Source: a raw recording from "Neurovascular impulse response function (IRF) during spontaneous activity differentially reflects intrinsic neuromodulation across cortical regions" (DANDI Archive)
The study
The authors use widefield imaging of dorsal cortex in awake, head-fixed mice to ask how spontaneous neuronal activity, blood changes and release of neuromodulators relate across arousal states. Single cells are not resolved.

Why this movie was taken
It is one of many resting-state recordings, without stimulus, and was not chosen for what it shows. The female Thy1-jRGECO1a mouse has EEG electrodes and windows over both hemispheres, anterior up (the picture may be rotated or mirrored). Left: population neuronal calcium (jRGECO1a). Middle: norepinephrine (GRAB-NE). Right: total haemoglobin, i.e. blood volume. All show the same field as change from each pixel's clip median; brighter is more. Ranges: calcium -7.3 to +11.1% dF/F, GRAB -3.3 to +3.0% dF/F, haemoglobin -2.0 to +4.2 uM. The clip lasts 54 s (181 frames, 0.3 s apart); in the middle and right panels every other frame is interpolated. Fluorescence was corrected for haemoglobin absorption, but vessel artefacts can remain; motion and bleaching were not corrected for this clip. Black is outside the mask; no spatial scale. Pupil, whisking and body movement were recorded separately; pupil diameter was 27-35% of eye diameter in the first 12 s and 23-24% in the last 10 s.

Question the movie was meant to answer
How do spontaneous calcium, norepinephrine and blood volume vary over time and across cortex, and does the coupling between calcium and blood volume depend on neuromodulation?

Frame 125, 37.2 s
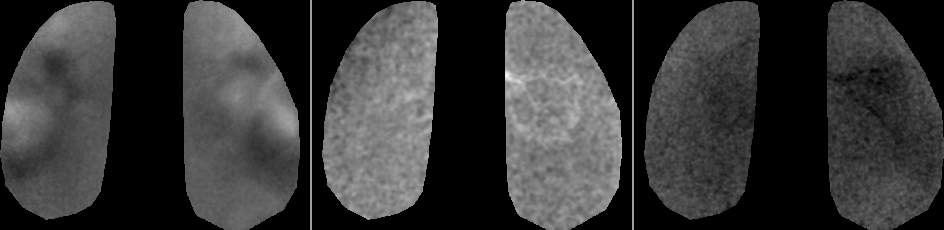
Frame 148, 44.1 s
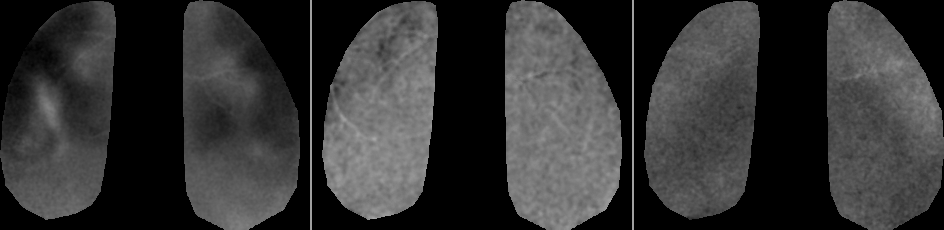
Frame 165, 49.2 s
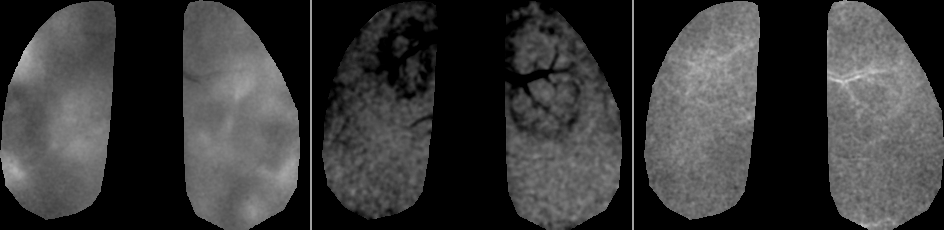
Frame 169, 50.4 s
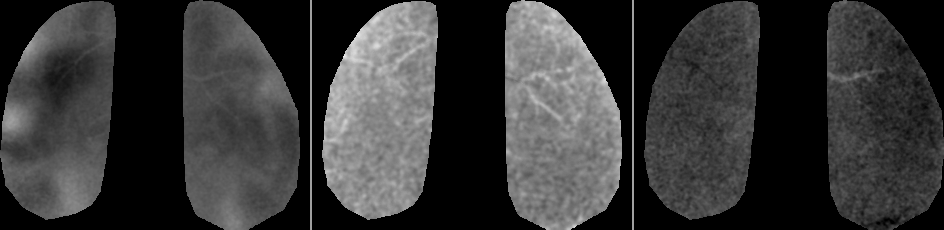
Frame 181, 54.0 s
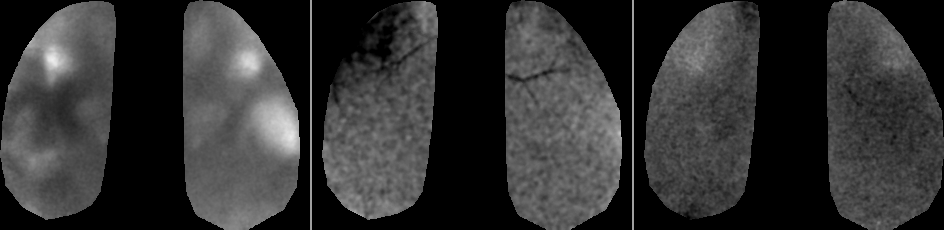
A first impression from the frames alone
An asymmetric calcium motif recurs: mirrored anterolateral foci with a large lateral patch on one side only. Seen: at 41.4 s, compact foci are active at matching anterolateral sites in both hemispheres, with a large lateral patch strong in only one hemisphere. At 54.0 s, 12.6 s later, nearly the same arrangement returns, including the same stronger lateral side. At 52.2 s one of the foci is active alone at that site. The notes describe the events separately but not that the whole configuration, asymmetry included, recurs. Inference: a stereotyped ensemble linking anterolateral (possibly orofacial or secondary motor) and lateral (possibly somatosensory) cortex is being reactivated. It could reflect a preferred cortical or thalamocortical circuit, or an unscored one-sided face or whisker action. Two occurrences in one clip could be chance.

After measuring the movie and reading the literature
Fixed twin frontal spots with a variable patch
In resting mice, two small mirror-image frontal cortex spots repeatedly light up together, but most such episodes (11 of 17 in three recordings) had no large one-sided patch beside them, and in another recording of the same animal one episode had the patch on the opposite side, so a fixed lopsided circuit is not shown.

The test that matters most counts partly against my reading, so it comes first. In this clip 4 of 5 episodes of bilateral foci include a strong right lateral patch and none a strong left one; the first reader missed two of them, at 17.7 and 19.2 s. The signed bias exceeds most shift nulls, though the regions were chosen on these frames. It does not extend to the same mouse's other run (0 of 6 right, 1 left) and is weak in a second mouse (1 of 6 right). Over three movies, 11 of 17 episodes have no strong one-sided patch.

The two named frames are as described. At 41.4 and 54.0 s a small bright focus lies at mirror-image anterolateral sites in both hemispheres, and only the right lateral cortex carries a large patch. Neither frame is saturated or duplicated.

The foci are the robust part. They are fixed hotspots of variance in both runs of this mouse and similar ones appear in the second bilateral mouse. Left and right foci correlate in 3 of 3 movies (0.78, 0.73, 0.67; null 95th percentile at most 0.21).

The patch is the variable part. Its centroid moves about 20 pixels and its overlap between the two frames is 0.35. Within the same runs the lateral cortex is dark or lit on both sides 0.3 s earlier. The whole-map correlation of 0.68 is ordinary: the median frame finds a match of 0.67. In the same mouse's other run, frame 119 shows both foci with a large LEFT patch; the mirrored 54.0 s map matches it at 0.79 (96th percentile of mirrored matches), against 0.66 unmirrored. The mirrored 41.4 s map is less telling (0.68, 65th percentile). So the side can flip, on one clear episode.

The best reading is a bilateral anterolateral frontal node overlapping with fast, sometimes one-sided lateral events. Resting fluctuation and bilateral symmetry of this region are published for the same transgenic line (PMC10592480). What remains as new is a possible coincidence with one-sided lateral events, above an episode-level null only in this clip.

Excerpting matters: 54 s clips, every third frame, clip-median subtraction, and a second event truncated by the clip's end. Delays under 0.3 s could make bilateral events look one-sided; none longer is seen. Cause, mechanism, area identity and side-specific face movement are untested. The source paper could not be opened.

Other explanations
1. Stereotyped right-sided ensemble (first reader), perhaps temporary in this clip: about 10%. For: 4 of 5 episodes right, none left; signed p mostly <0.05. Against: patch position differs, match ordinary, 0 of 6 right in the same mouse's other run, which holds a mirrored case.
2. Foci loosely coupled to one-sided lateral events of either side: about 20%, compatible with the best explanation. For: |asymmetry| at focus frames above overall at threshold 2 in 3 of 3 movies (frame p 0.037, 0.037, 0.012). Against: at threshold 1.5 p is 0.10, 0.32, 0.06; counted by episode p is 0.03-0.08 in this clip but 0.58-0.60 and 0.32-0.58 in the other two; earlier result also varied with the ROI.
3. Unscored one-sided whisker or face movement: about 10% for individual frames. Whisking and body values in the 2 s bins around both frames are at or below the recording medians and bin correlations are 0.09 and 0.08, but side-specific video is missing.
4. Haemodynamic, motion or display artefact: under 5% for the foci. They are not vessel-shaped and recur in another animal; haemoglobin rises after the calcium at 41.4 s. Motion was not corrected and was not measured here.
5. Sampling and excerpting: calcium is every third 10 Hz frame, lateral lag-1 autocorrelation is 0.2-0.3, and the second event is cut off by the end of the clip. A left-right delay under 0.3 s could make a bilateral event look one-sided. At 0.3 s steps lateral cross-correlation peaks at zero lag in 3 of 3 movies, so no longer delay is seen.

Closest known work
NEAREST: PMC10592480 (Cell Rep 2023, opened): widefield Thy1-jRGECO1a in awake mice. Same: at rest the anterior lateral frontal cortex (possibly ALM) fluctuates strongly at about 0.1-6 Hz, more at low arousal, becomes more bilaterally symmetric and less synchronised with posterior cortex, without discernible sensory input or motor output. Differs: passages read do not report one-sided lateral patches or their coincidence with the foci, and say rest patterns tend to be symmetric. Left as new: only a possible coincidence of foci with one-sided lateral events, not established here.
PMC5328594 (eLife 2017, opened): spontaneous cortical motifs, anaesthetised and awake; barrel neurons linked to barrel and motor cortex of both hemispheres; thalamic neurons to unilateral and bilateral maps. Differs: spike-triggered averages, GCaMP.
PMC5648115 (PLoS One 2017, opened): homotopic motor connectivity in infraslow and delta calcium, awake. Differs: correlation maps, not single events.
PMC6086870 (opened): contralateral barrel responses with bilateral motor components, stimulus-evoked.
PMC7758068 (opened): head-fixed mice often fall asleep, raising bilateral correlation; a state confound.
PMC11177117 (opened): two-hemisphere jRGECO1a/GRAB system; no motif analysis in passages read.
PMC3928052 and PMC5206542: not in the open collection; known only from citations.

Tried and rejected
Whole-map similarity as evidence of a special motif: match is ordinary and not more frequent than under hemisphere shifts. Antisymmetric match 139-181 (r 0.68): opposite-sided frames match the sign-reversed 181 pattern better (84 -0.89, 130 -0.83, 114 -0.83). Signed side preference across movies: not consistent. First asymmetry test in the other mouse used ROIs mirrored about this mouse's midline; redone with tilt-corrected ROIs, which changed 0 strong-right episodes to 1 of 6. Left-right alternation after a strong asymmetric frame: next frame opposite in 13 of 28, 8 of 17, 5 of 8, i.e. chance. Coarse whisking, body movement, pupil: nothing clear. Saturation, repeated frames: not an explanation. Source paper, Mohajerani 2013 and Ma 2016: not available.

